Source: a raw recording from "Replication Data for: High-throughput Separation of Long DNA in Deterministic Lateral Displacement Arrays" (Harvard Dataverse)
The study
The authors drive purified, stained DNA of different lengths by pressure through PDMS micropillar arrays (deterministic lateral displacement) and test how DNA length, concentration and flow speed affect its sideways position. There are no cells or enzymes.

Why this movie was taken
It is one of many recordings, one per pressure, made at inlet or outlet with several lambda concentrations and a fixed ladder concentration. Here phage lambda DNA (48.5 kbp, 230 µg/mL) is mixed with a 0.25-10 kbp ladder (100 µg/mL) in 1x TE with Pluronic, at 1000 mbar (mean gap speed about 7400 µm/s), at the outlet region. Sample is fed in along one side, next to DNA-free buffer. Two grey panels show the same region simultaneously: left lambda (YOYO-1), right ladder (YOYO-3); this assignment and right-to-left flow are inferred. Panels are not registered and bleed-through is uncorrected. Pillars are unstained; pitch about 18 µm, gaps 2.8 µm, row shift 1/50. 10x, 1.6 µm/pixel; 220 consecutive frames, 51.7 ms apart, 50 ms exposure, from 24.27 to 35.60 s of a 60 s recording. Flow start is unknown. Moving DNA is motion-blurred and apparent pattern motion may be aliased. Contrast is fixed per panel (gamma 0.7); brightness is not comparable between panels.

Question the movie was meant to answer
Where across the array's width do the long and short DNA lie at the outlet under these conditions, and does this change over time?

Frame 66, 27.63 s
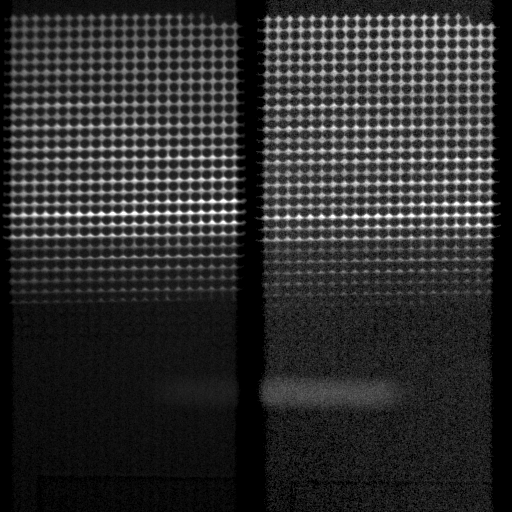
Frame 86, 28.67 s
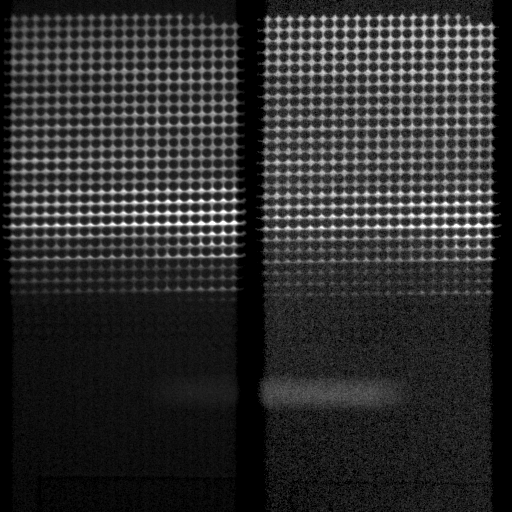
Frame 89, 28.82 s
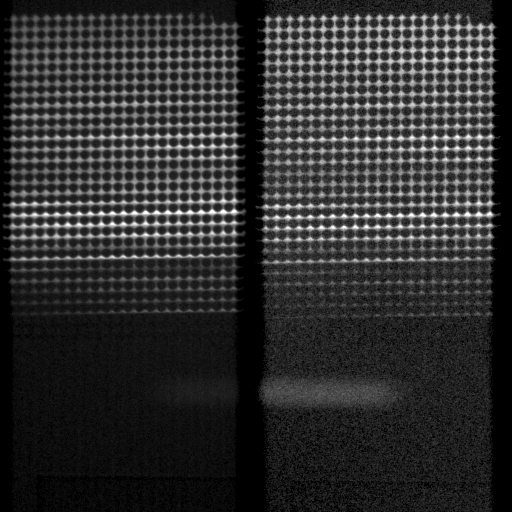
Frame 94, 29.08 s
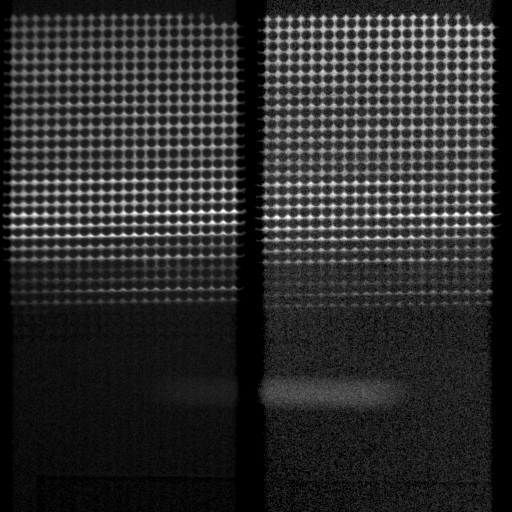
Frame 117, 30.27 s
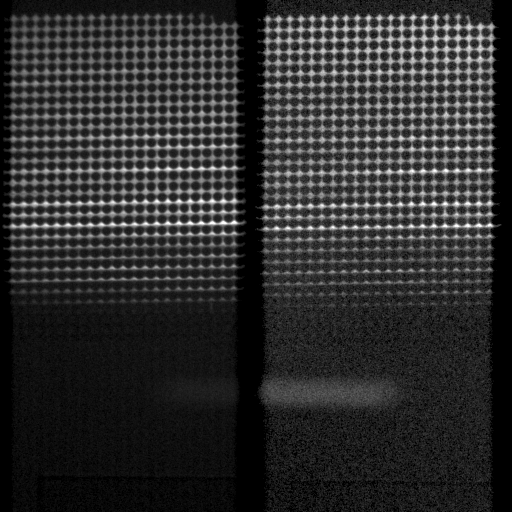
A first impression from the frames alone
Dense lambda patches load deep lanes first, then lanes successively nearer the buffer. Frames: at 27.58-27.73, 28.87-28.98, 29.13-29.29, 33.79-33.99 and 35.24-35.34 s, the upstream loading appears in lanes progressively nearer the buffer, at an apparent 0.7-1 mm/s sideways. One sequence (32.03-32.13 s) ran differently. Established: lambda diffusion is far too slow, and concentrated DNA is known to form viscoelastic waves in pillar arrays. Inference: a dense patch with a slanted front sweeps past the outlet, so the lanes are filled by a collective wave rather than by coils sorted one by one. At about 3.5 mm/s downstream, the front would be tilted roughly 10-20 degrees from the flow axis. A constant tilt would be a measurable signature that the notes do not test.

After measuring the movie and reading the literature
Slanted DNA-rich patches sweep a sorting array
In one recording of a fast, concentrated DNA stream, 66 of 86 pairs of lanes showed the lane nearer the clean buffer brightening slightly later, as if DNA-rich patches were slanted to the flow, but two recordings with thirteen to sixty times less long DNA showed the same order in their short DNA, so the cause is open.

The test that matters most came out against the first reader's explanation. If the ordered brightening of lanes were special to concentrated long DNA, recordings with little lambda should lack it. They do not: in the ladder panel of two such movies, 14 of 18 and 16 of 18 lane pairs show the same order. A low-lambda run at the same flow speed, an upstream view and a pressure log, which would settle the matter, were not available.

The order itself is real in the main movie. Of 86 pairs of lanes two to five apart, 66 have the lane nearer the buffer lagging, more than in any of 300 shuffles of lane order, and both halves of the movie agree. The lag grows by about 12 ms per lane while patches move downstream at about 3.6 mm/s, a slant of about 22 degrees. Matching within single frames gives about 27 degrees. The reader's 10-20 degrees was too low.

It is a tendency. Twenty pairs do not follow, correlations are 0.13 or less, coherence fades by about six lanes, and lanes at the buffer edge show no significant order. A pattern shared by all lanes carries about half of the effect. The supposed exception has the same sign.

Could the recording make it? The 50 ms exposure smears patches by about 180 um along the flow but has no preferred lateral direction; depth is averaged in widefield. Row-by-row camera readout has the right sign but is about ten times too small. The excerpt is consecutive, but covers 11 of 60 s of one run. The fast movies cannot resolve a tilt, and at 50 mbar the test is too insensitive to show absence.

Two causes remain. Viscoelastic DNA waves are reported by the source paper for T4 DNA in this device, and PMC10893274 gives oblique lambda waves whose lengths imply about 27 degrees (my arithmetic). Fluctuations here are much larger than in the low-lambda ladder. I put waves at about 45%. Alternatively, patches from the feed may be sheared on the way: a speed difference of 0.2% per lane over 23 mm would suffice (inference), and this would also act at low lambda. I put that at about 35%.

Nothing measured DNA crossing lanes, so collective filling is unshown. What might be new is one-sided lean, since unshifted round pillars give both wave orientations equally, but one recording and the low-lambda result make that a weak lead.

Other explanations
(a) Shear of patches by small speed differences between lanes, accumulated along the 23 mm array, or a front already oblique at the inlet (about 35%). For: would also act with low lambda, as seen. By my arithmetic 12 ms per lane over about 6.3 s needs only 0.2% speed difference per lane, far below what transit can resolve (1.63 deep, 1.62 middle); constant lag along the 0.37 mm view does not exclude it. Against: edge lanes are faster (1.22), which tilts the other way, though the order is not significant there; patches would have to keep their identity along the array.
(b) Feed or pressure pulsing (about 10% alone). Straight pulses would not give growing lag or same-frame tilt, but combined with (a) they would. Background correlates only 0.05 with lanes; a shared pattern carries about half the asymmetry.
(c) Row-shift geometry: about 0.1 ms per lane against 12 (inference), about 2%.
(d) Rolling shutter: right sign, but at most about 1 ms per lane and about 4 um per lane in one frame, against 12 ms and 34 um (inference), about 3%.
(e) Light spread between neighbours: zero lag, adjacent lanes only, about 2%.
(f) Chance: excluded by both nulls in this movie, about 1%.
The remainder is unassigned.

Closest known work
PMC10893274 (opened, passages), nearest: lambda DNA at C/C* about 4 in quadratic arrays forms regular oblique waves, peaks near 300 um along and 150 um across the flow; says waves interfere in DLD sorting, citing the source paper. Same: oblique DNA patterns, similar angle. Different: full-width sample, no sheath, no 1/50 shift, no lane lags.
PMC10603618 (opened, passages): round pillars give two mirrored wave orientations equally often; triangular pillars select one. Same: one orientation dominates. Different: pillar shape, not row shift or sheath.
PMC9611613 (source, opened): undulations and a wave peak of T4 DNA in this device; no tilt.
PMC5827740 (not opened, abstract only): viscoelastic fluids in DLD; abstract mentions no waves.
The original wave report (D2LC01051H) was not found in the searchable collection.
Left as new: only a measured slant with one sign in one row-shifted array recording.

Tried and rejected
Rejected: a full-width sweep (correlation gone by about 6 lanes); a reversed event at 32.03-32.13 s (same sign); a sharp period (power falls broadly from 0.1 to 9 Hz); two panels as independent repeats. Corrected after rechecking: I first called the low-lambda movies inconclusive; the pair count shows the same order in their ladder panels. I first treated 50 mbar as showing absence; its sensitivity is too low. I first excluded speed shear; only shear matching the faster edge lanes is excluded, not small differences accumulated along the device.

